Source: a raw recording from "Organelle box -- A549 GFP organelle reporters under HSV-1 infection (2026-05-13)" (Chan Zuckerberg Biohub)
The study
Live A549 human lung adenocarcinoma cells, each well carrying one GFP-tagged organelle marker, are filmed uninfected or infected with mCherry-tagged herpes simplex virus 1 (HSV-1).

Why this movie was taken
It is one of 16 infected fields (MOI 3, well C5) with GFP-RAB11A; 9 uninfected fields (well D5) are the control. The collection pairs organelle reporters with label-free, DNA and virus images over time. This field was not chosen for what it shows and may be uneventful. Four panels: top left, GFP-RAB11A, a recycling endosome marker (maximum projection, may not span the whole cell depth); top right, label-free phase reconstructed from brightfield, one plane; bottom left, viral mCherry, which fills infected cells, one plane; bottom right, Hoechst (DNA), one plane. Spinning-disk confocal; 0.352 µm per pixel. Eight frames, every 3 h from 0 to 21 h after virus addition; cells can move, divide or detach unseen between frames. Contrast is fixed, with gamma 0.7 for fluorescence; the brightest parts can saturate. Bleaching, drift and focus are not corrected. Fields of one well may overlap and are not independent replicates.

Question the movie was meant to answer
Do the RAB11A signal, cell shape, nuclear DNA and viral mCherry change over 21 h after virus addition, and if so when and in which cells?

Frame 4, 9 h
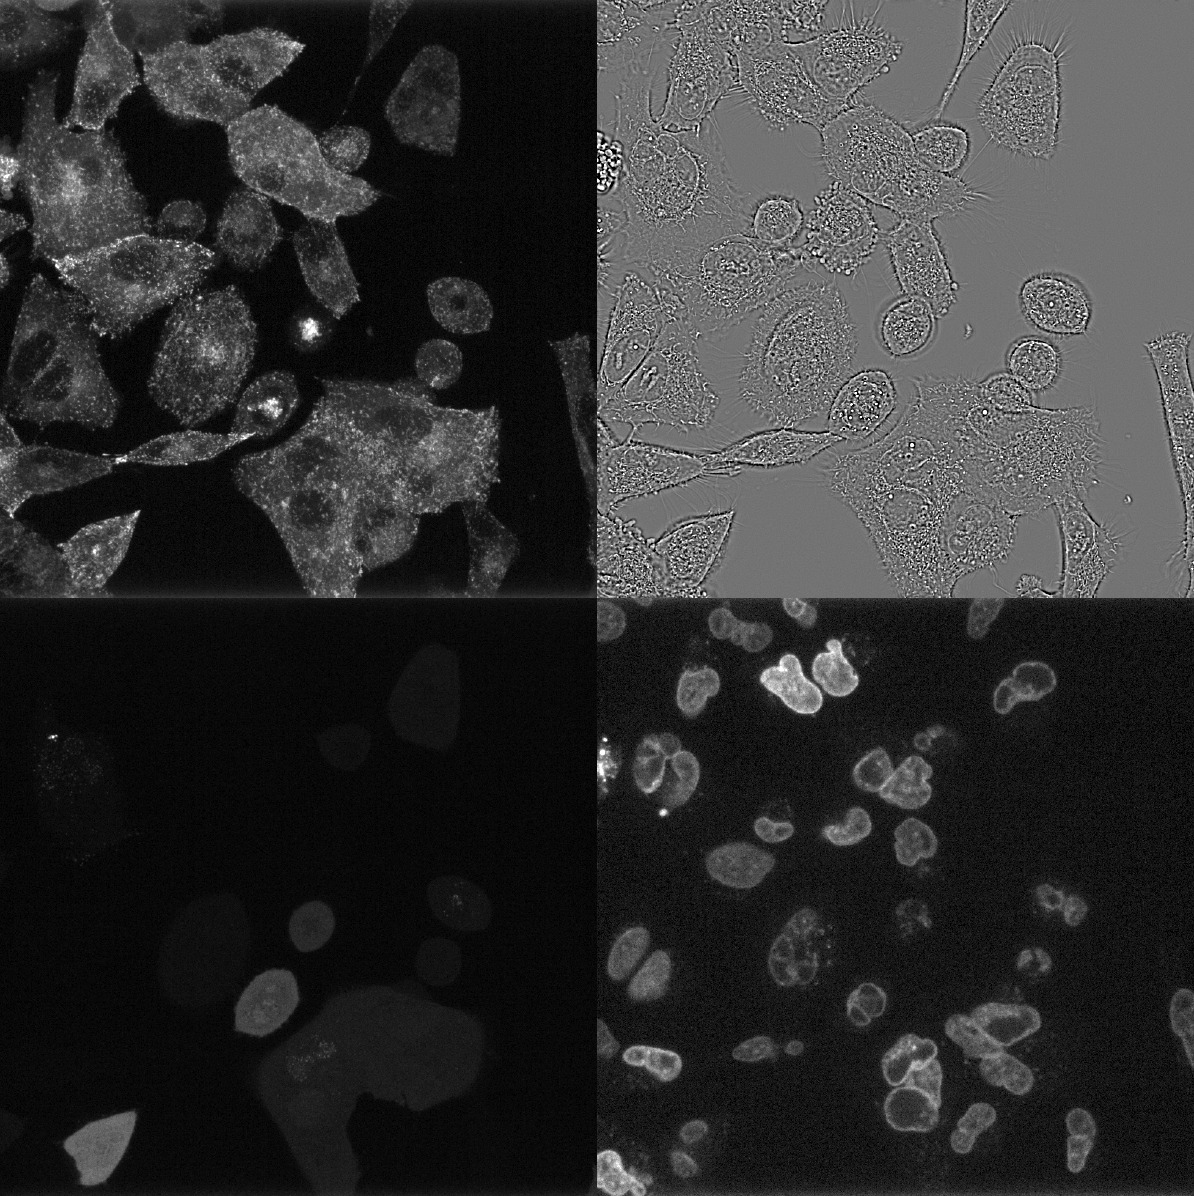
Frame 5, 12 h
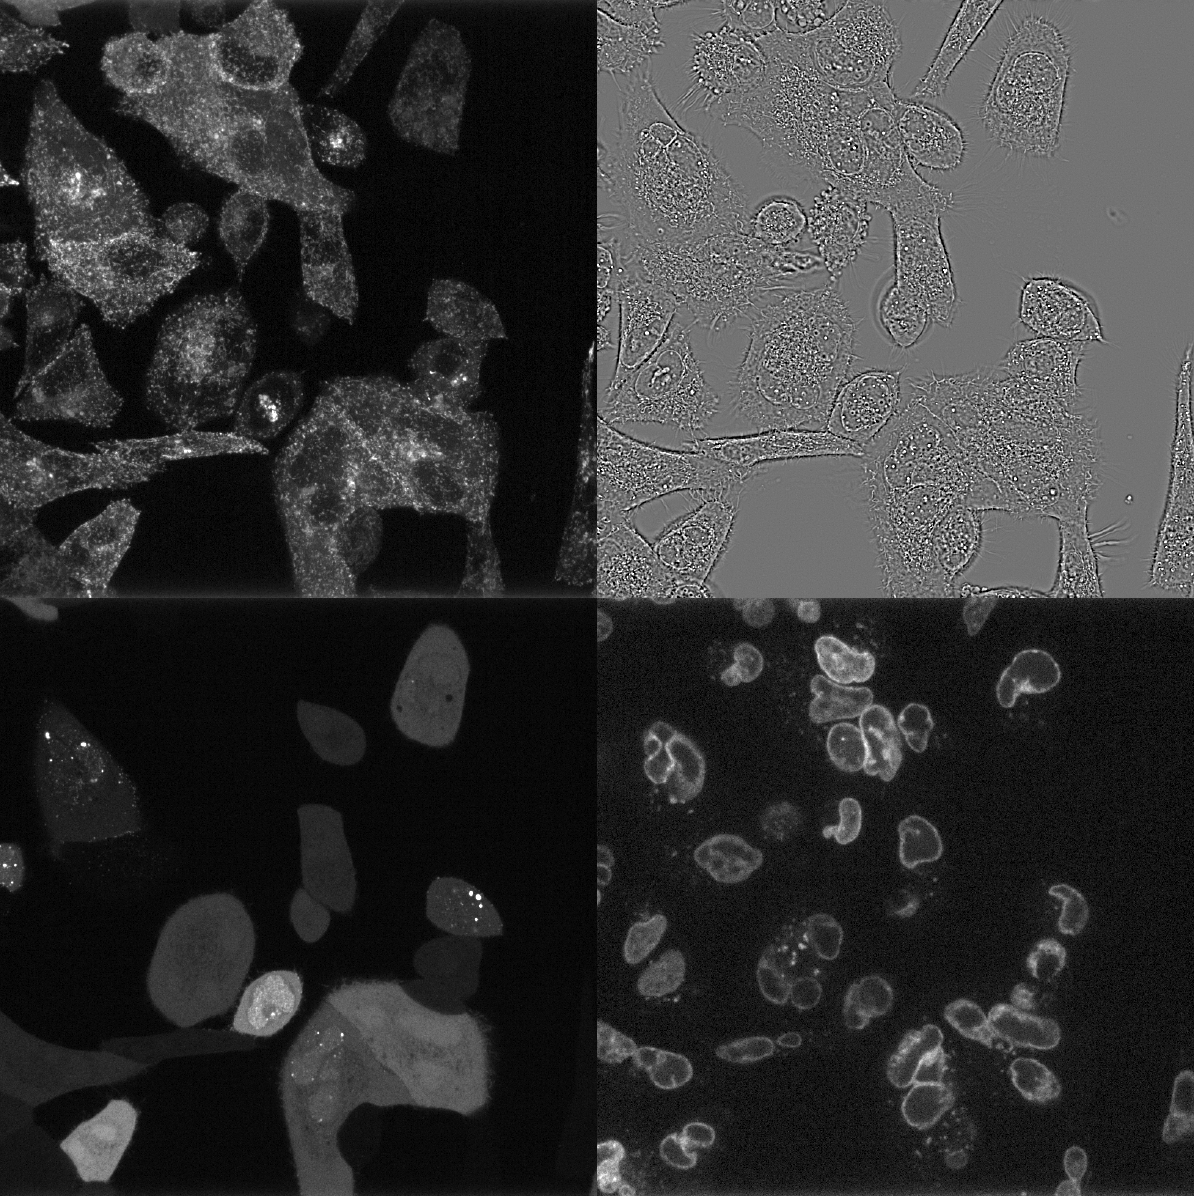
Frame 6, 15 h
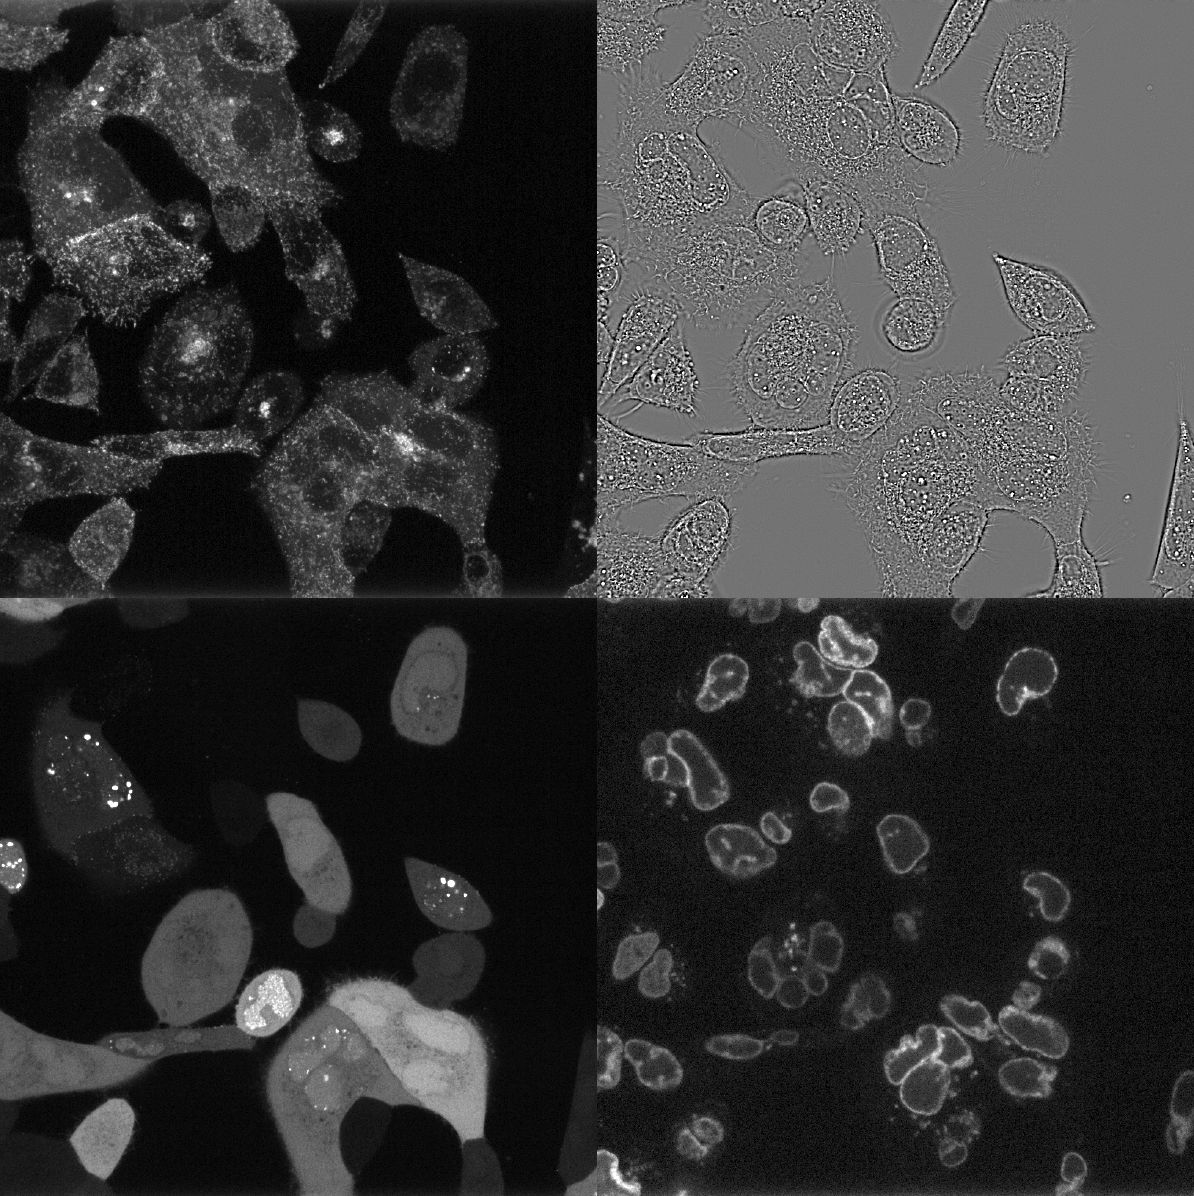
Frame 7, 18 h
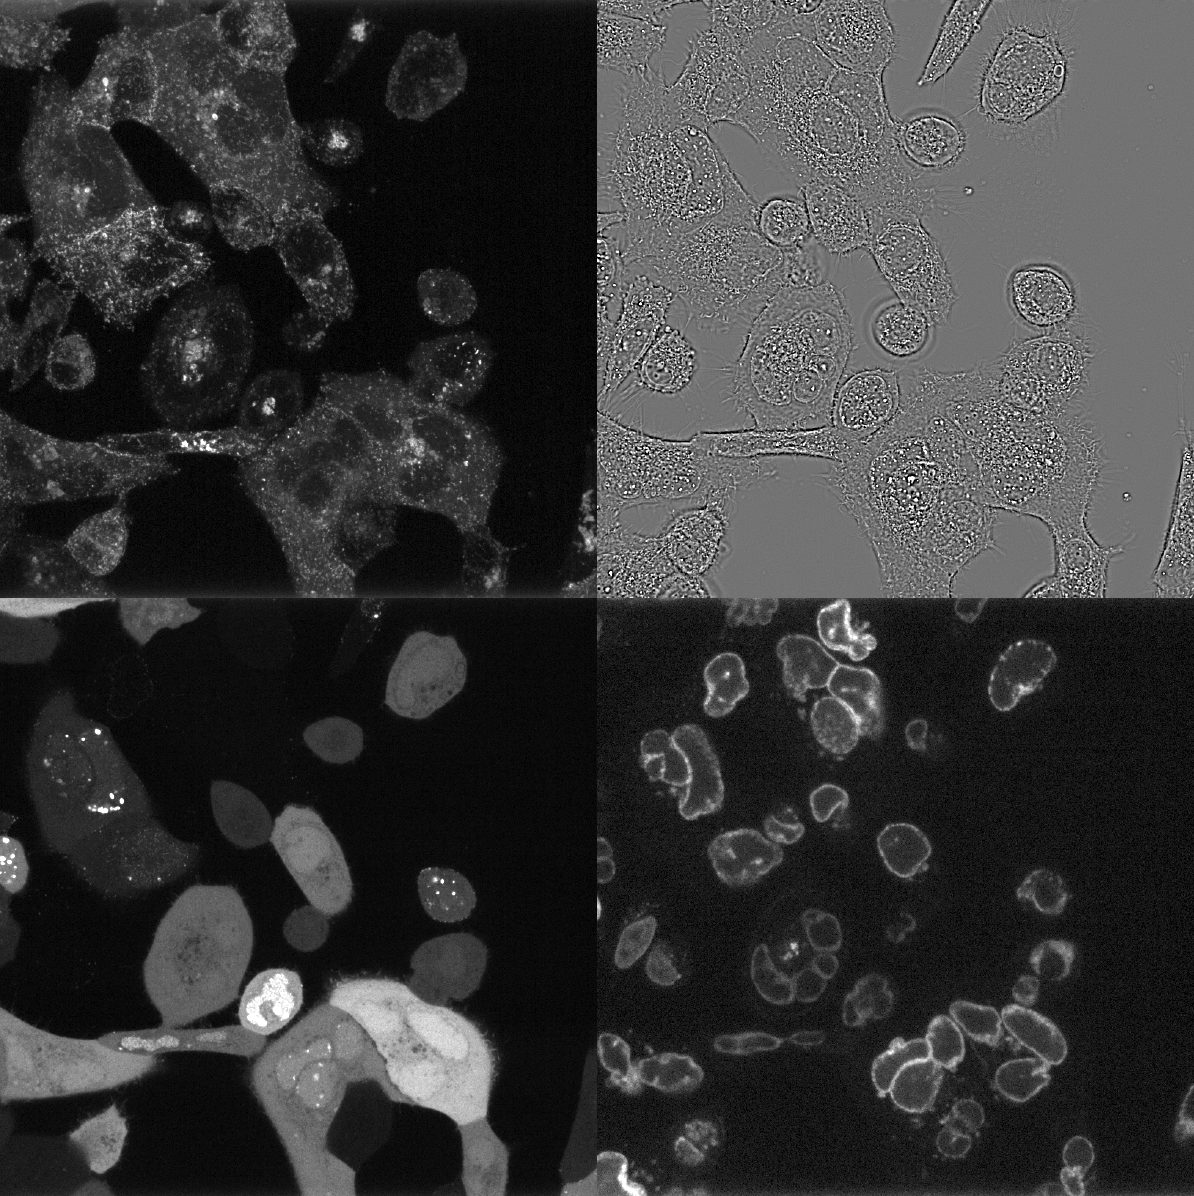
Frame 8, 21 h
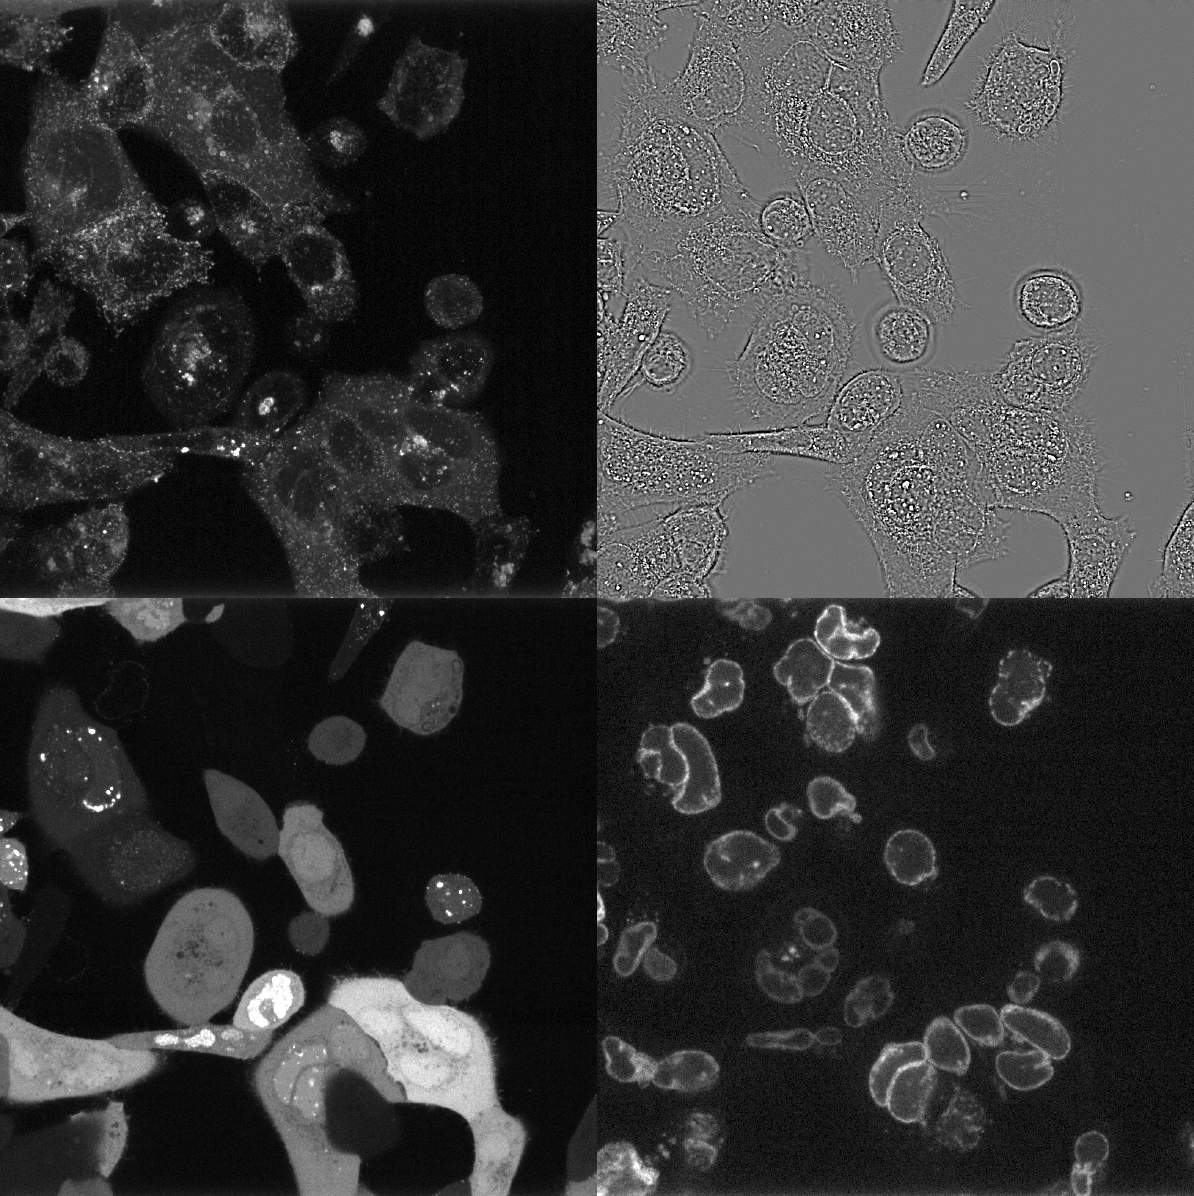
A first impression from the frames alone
Thin mCherry outline around nuclei of cells with almost no cytoplasmic mCherry. Seen: a faint, partly dotted mCherry contour surrounds the nuclear area while the rest of the cell remains near background. This is not expected of a soluble fill. Known: incoming HSV-1 capsids dock at nuclear pores, and some viral proteins collect at the nuclear envelope. Inference: a tagged structural product may be accumulating at the envelope before bulk expression, or capsids from neighbours may be docking there in secondary infection. Perinuclear ER autofluorescence or spectral leak must be excluded.

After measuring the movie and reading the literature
Virus-coloured dots line one infected cell's nucleus
In one cell with almost no red virus reporter in its body, red dots appear over the nucleus at 15 hours and form a thin line around it by 18 to 21 hours, perhaps labelled virus particles at the nuclear envelope; the second reported example is a ring on the outer surface of a rounded cell.

The mCherry reporter in this movie normally floods an infected cell. The first reader saw two cells in which it instead outlined the nucleus. One of the two holds up. The cause cannot be tested here: the tag is unnamed and there is no staining or drug control.

Cell A, in the upper-left cluster, shows no mCherry dots at 12 h. At 15 h dots lie over its nucleus, without a measurable rim (contrast 0.91, within controls). At 18 and 21 h they form a dotted, then nearly closed contour, with contrast about 5 to 7 by two versions of the measure. The largest value in 505 uninfected nucleus-frames is 1.73, and none of those has three or more dots. Bleed-through is unlikely: 15 other unfilled infected nucleus-frames with marginated DNA reach only 1.12, and the contour correlates weakly with Hoechst and GFP. The line is in a single plane, so projection did not create it; downsizing could merge dots into a line.

Cell B, at the left edge, is a misreading. Its ring follows the border of a rounded cell in GFP and phase, with the nucleus off-centre inside. Particles on the cell surface are the likely explanation (inferred).

My reading is that labelled virus particles collect at A's nuclear envelope (about 0.65). Their origin is open. Two other weakly filled cells, one in this movie and one in C_5_3, show dots in the nuclear area, and in C_5_3 they later line the nuclear edge. A's DNA is already marginated when its dots appear. This order suits newly made particles (0.35). A's strongly infected neighbours, its lack of fill and the dots coating cell B suit particles arriving from outside (0.30). Against the first, A keeps few deep nuclear dots later; against the second, it is probably already infected. The small outward offset of the contour is mixed with a registration shift, so the side of the envelope is unknown. A membrane-targeted viral protein (0.2) remains possible, and rims hidden under strong fill were not excluded.

The closed contour did not recur in three other infected fields, where only 19 unfilled late nucleus-frames could be tested.

The record does not describe this. The nearest paper opened shows tagged capsids at a neighbour's nuclear rim (PMC3432071); another shows a late mCherry-capsid rim in pUL16 or pUL21 mutants but not wild type (PMC10718459). What is left as new is the time order in one cell. Knowing the construct would settle much of it; staining capsid, pores and lamin would do most of the rest.

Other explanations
1) Membrane-associated or envelope-targeted tagged viral protein, at low level or from a variant genome. For: nearly closed line at 21 h. Against: dotted at first. A screen of dimly filled late nuclei found 4 of 51 frames above 2: 3 from one C_5_3 field, where the dotted cell accounts for the inspected ones, and 1 in C_5_13, an edge of a brighter neighbour; no continuous rim in a dim cell. About 0.2. In more strongly filled nuclei 9 of 100 frames exceeded 2, but these were not inspected and fill edges can cause it, so a rim under fill is not excluded.
2) Soluble mCherry or a fragment sticking to the envelope: nothing specific for it; about 0.08.
3) Hoechst or GFP bleed-through, autofluorescence, display artefact: against it, 15 marginated unfilled infected nucleus-frames at or below 1.12, uninfected maximum 1.73, low correlations. About 0.04.
4) Halo from bright neighbours: against it, a thin line closed round the nucleus, seen in sectors near background. About 0.03.

PROCESSING: mCherry and Hoechst are single planes, so projection cannot make the line. Gamma 0.7 and fixed contrast exaggerate dim signals but apply equally to controls. Downsizing can merge dots into a line, so 'continuous' is not proof of a membrane protein. One plane cannot separate dots inside the nucleus from dots on its top or bottom. Eight frames 3 h apart do not follow individual dots.

CELL B: particles on or at the cell surface about 0.85; nuclear rim under 0.05.

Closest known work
NEAREST: PMC3432071 (opened in passages): HSV-1 with fluorescent VP26 capsids. The Fig. 3 caption and text report particles spreading from a transfected cell and sitting at a neighbour's nuclear rim, and describe nuclear VP26 aggregates. Same: dotted label on the nucleus of a cell next to producers; nuclear dots or blobs in some cells. Differs: known capsid tag, fixed cells; here DNA is already marginated, the tag is unknown and one cell is followed over time. That time order in one cell is all that is left as new.

PMC10718459 (opened in passages): mCherry-VP26 HSV-2 accumulates at the nuclear periphery at 18 h in pUL16 or pUL21 mutants, unlike wild type; pUL21 itself has a nuclear-rim pool. Same: late mCherry nuclear rim. Differs: HSV-2 mutants, Vero cells, fixed.

PMC12716837 (opened in passages): eYFP-VP26 and gM-mCherry HSV-1; no matching low-fill rim in the passages read.

PMC6570482 (opened in passages): variable and abortive infection of single cells; relevant to low reporter, not to the rim.

PMC8673650 (abstract only): live capsid tracking against marginated chromatin. PMC8402719 and PMC4471197 (abstracts only): pUL34/pUL31 egress complex at the nuclear envelope, basis for rival 1.

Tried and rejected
First rim screen (global threshold) failed to recover A; rebuilt with split nuclei and sectors and repeated with looser sectors. Outward offset as proof of the cytoplasmic face: rejected, quadrant shifts. Bulk comparison of bright Hoechst pixels with the neighbouring cluster: gave 14.3 there against 16.5 in A, but included filled-cell pixels; replaced by the marginated-nucleus count. 'Rim precedes bulk expression': not supported, A does not fill by 21 h. Cell B as a second nuclear case: rejected. My earlier preference for incoming capsids: dropped after seeing nuclear dots first in two other cells.

